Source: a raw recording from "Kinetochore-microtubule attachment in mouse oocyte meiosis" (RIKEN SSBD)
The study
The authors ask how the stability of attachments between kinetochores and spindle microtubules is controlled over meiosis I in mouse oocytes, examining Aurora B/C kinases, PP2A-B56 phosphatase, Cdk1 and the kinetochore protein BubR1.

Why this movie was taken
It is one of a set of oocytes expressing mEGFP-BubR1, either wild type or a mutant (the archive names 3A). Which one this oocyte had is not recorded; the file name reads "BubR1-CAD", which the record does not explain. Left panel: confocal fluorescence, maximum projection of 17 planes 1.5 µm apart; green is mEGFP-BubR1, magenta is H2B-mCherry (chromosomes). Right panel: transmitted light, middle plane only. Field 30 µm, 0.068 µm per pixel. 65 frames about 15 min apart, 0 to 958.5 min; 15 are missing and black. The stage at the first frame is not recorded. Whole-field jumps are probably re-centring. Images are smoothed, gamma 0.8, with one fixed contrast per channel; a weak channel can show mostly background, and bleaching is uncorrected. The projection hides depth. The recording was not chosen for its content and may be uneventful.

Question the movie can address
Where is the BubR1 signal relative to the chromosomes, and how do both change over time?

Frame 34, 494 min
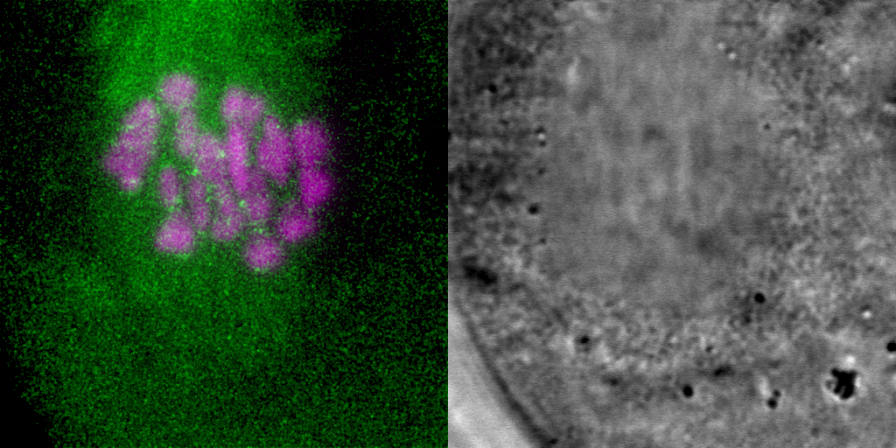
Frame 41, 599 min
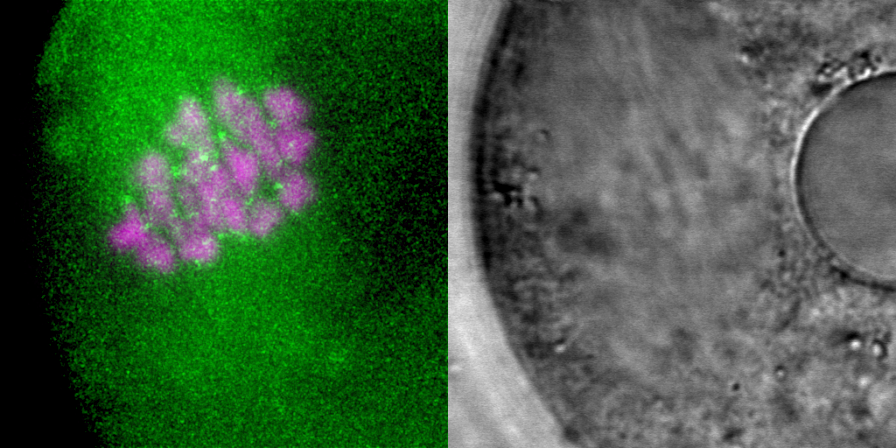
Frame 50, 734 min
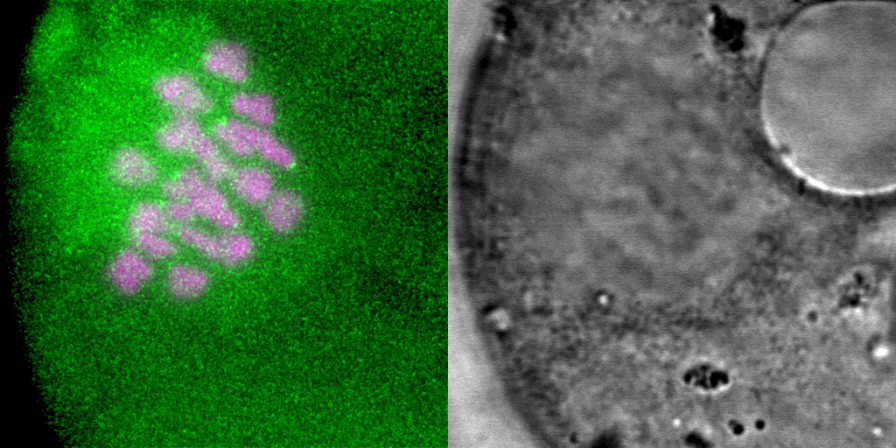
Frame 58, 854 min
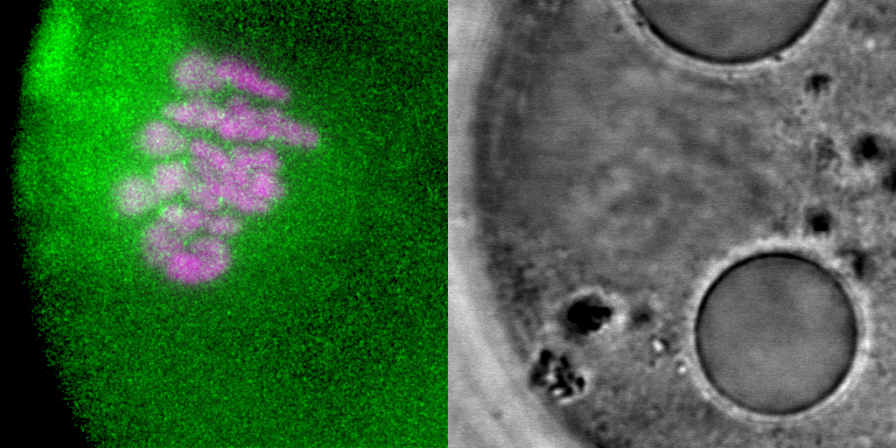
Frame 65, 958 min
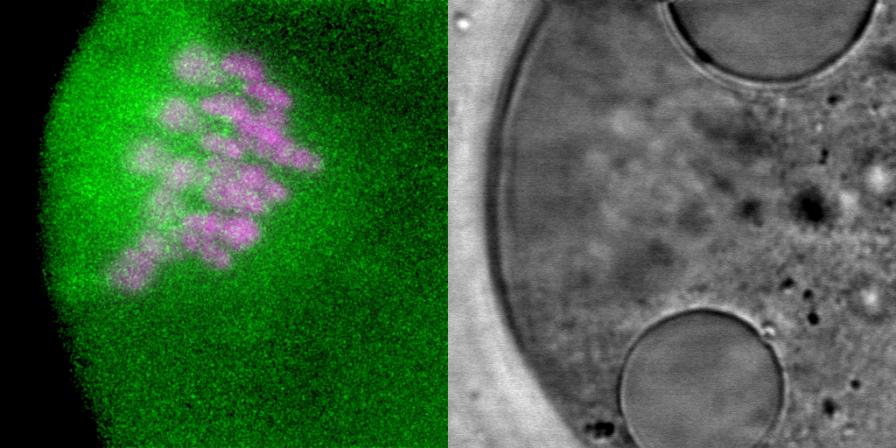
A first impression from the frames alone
Homologues stay joined about 15.5 hours after envelope breakdown although kinetochore BubR1 has faded. Seen: BubR1 foci line both plate edges at 509-524 min and are barely separable from the diffuse pool by 734 and 929-958 min, yet about 18-20 bodies remain and no two sets separate. Known: foci loss usually accompanies mature attachment and checkpoint silencing. Inference: the arrest may be uncoupled from visible kinetochore BubR1, for example through excess soluble BubR1 in cytoplasmic checkpoint complexes, a few unsatisfied kinetochores, or a cyclin/securin or separase defect.

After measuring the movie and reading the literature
Undivided egg slowly loses visible BubR1 spots
One of four mouse eggs never separated its paired chromosomes in about 15.5 hours while the BubR1 spots on its chromosomes dimmed into a rising background, but a few spots remained late and faint ones could not have been seen, so whether the block is independent of those spots cannot be told.

The cause of this arrest was not tested and cannot be from these data: there is no Mad2, securin or cyclin reporter, no checkpoint inhibition, no unprojected stack and no recorded construct. What follows is what was seen in one oocyte of four.

A mouse oocyte normally separates its homologues some hours after the envelope breaks down. Here the nucleolus vanishes by 30 min, and at 958 min the chromosomes still form one group with no polar body. Late H2B signal is within the early range. That sum is rough: it dips to half at 509-524 min, but those frames show a single plate and the signal returns. Two siblings are seen in anaphase at about 389 and 464 min; in the third, division by about 524 min is inferred.

The dimming of BubR1 is also real. Detectable foci number 16-17 at 569-599 min, 8 at 689, and between 1 and 8 from 734 min on. They do not all vanish: a spot at the tip of a stretched bivalent is visible in several frames to about 838 min. The extent of loss is uncertain, because the diffuse pool more than doubles and the picture is a maximum projection. Pasted full-strength foci were recovered in 45-100% of trials in late frames, half-strength ones in 0-28%. Many foci at their earlier brightness are gone; kinetochores are not shown to be empty. The projection could have produced part of the apparent fading, but not the absence of anaphase.

The reader inferred that arrest may be uncoupled from visible kinetochore BubR1. Evidence points both ways. Two siblings entered anaphase with about 15 and 9 foci still detectable in the last frames before, and this oocyte showed similar numbers some 165-225 min later, so slow decline in a stalled oocyte would fit. Against that, for its final 3.7 h most frames show fewer foci than those siblings had, and it remained arrested; and L16 spent about 8 h in meiosis I with hardly any foci. Kinetochore BubR1 also recruits PP2A-B56, so its amount does not read out the checkpoint.

One failure in four is ordinary: controls elsewhere extrude polar bodies in about 78-84% of cases. The nearest opened paper finds that only 51% of GFP-Mad2 injected oocytes extrude one. The source article could not be read.

Verdict: arrest and dimming confirmed in 1 of 4 oocytes; uncoupling cannot be told. Late Mps1 inhibition with a Mad2 or securin reporter would decide.

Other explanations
Causes, all untested; probabilities are judgements.
(1) A few unsatisfied kinetochores keep the checkpoint on, about 35%. For: 7-8 foci in some frames at 763-823 min and H2B extent about 10-11 µm. Against: 1-3 foci in many late frames; the oocyte checkpoint is described as leaky and needing several unattached kinetochores; the tip focus sits on a stretched bivalent, which does not look unattached.
(2) Soluble complexes from excess tagged BubR1, about 15%. For: rising diffuse pool. Against: L23 reaches a similar displayed pool (about 0.5), but mostly after it divided, and contrast is set per movie, so this is no test.
(3) Cyclin, securin or separase failure, poor health or light damage, about 35%. Nothing here tests it.
(4) The 3A mutant with unstable attachments, about 15%. Genotype unrecorded; siblings divided, but their genotypes are unrecorded too.
Alternative readings of the images:
(5) It had divided during missing frames and is in metaphase II, under 3%: late H2B returns to the early range and chromosomes look as large as before by eye.
(6) Bleaching alone: unlikely, since diffuse green rises and late H2B holds.
(7) Masking by projection: likely contributes; it could hide foci at half strength.

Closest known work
Nearest: PMC2082075 (opened, passages): 51% of GFP-Mad2 injected oocytes extruded a polar body; the authors discuss checkpoint protein overwhelming silencing although kinetochores are attached. Same: extra checkpoint protein and failure to leave metaphase I. Differs: Mad2, no kinetochore BubR1 time course. Left as new: only a single-cell time course of BubR1 dimming during such an arrest.
PMC5770883 (opened, passages): BubR1-K243Q lowers polar body extrusion at 14 h; acetyl-mimic, fixed assays.
PMC4667640 (opened, passages): DNA damage arrest with kinetochore checkpoint proteins; undamaged controls 79-84% extrusion.
PMC5665484 (opened, passages): damage arrest is kinetochore based.
PMC8586017 (opened, passages): Cenp-V loss arrests about half of young oocytes, rescued by reversine; controls about 78%.
PMC5733479 (review, opened, passages): leaky oocyte checkpoint.
PMC7363986 (opened, passages): cites Yoshida 2015; most Mad2 gone by 6 h.
PMC11809923 (abstract only, not opened): Drosophila metaphase I arrest does not depend on checkpoint genes.

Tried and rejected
Anaphase hidden in missing frames: rejected by morphology and recovery of H2B (sibling anaphases as positive cases). H2B sum as an exact measure: rejected, because it swings by up to half without division. Saturation hiding foci: under 1% clipped. A first spot count with a loose null was replaced by spindle-matched nulls; the a check excess is too noisy to carry the argument. A claim of complete loss, and equally a claim of full retention, were rejected after the pasted-foci test, which was run only in the main movie. Brightness was not compared between movies. The last search was refused for lack of quota.

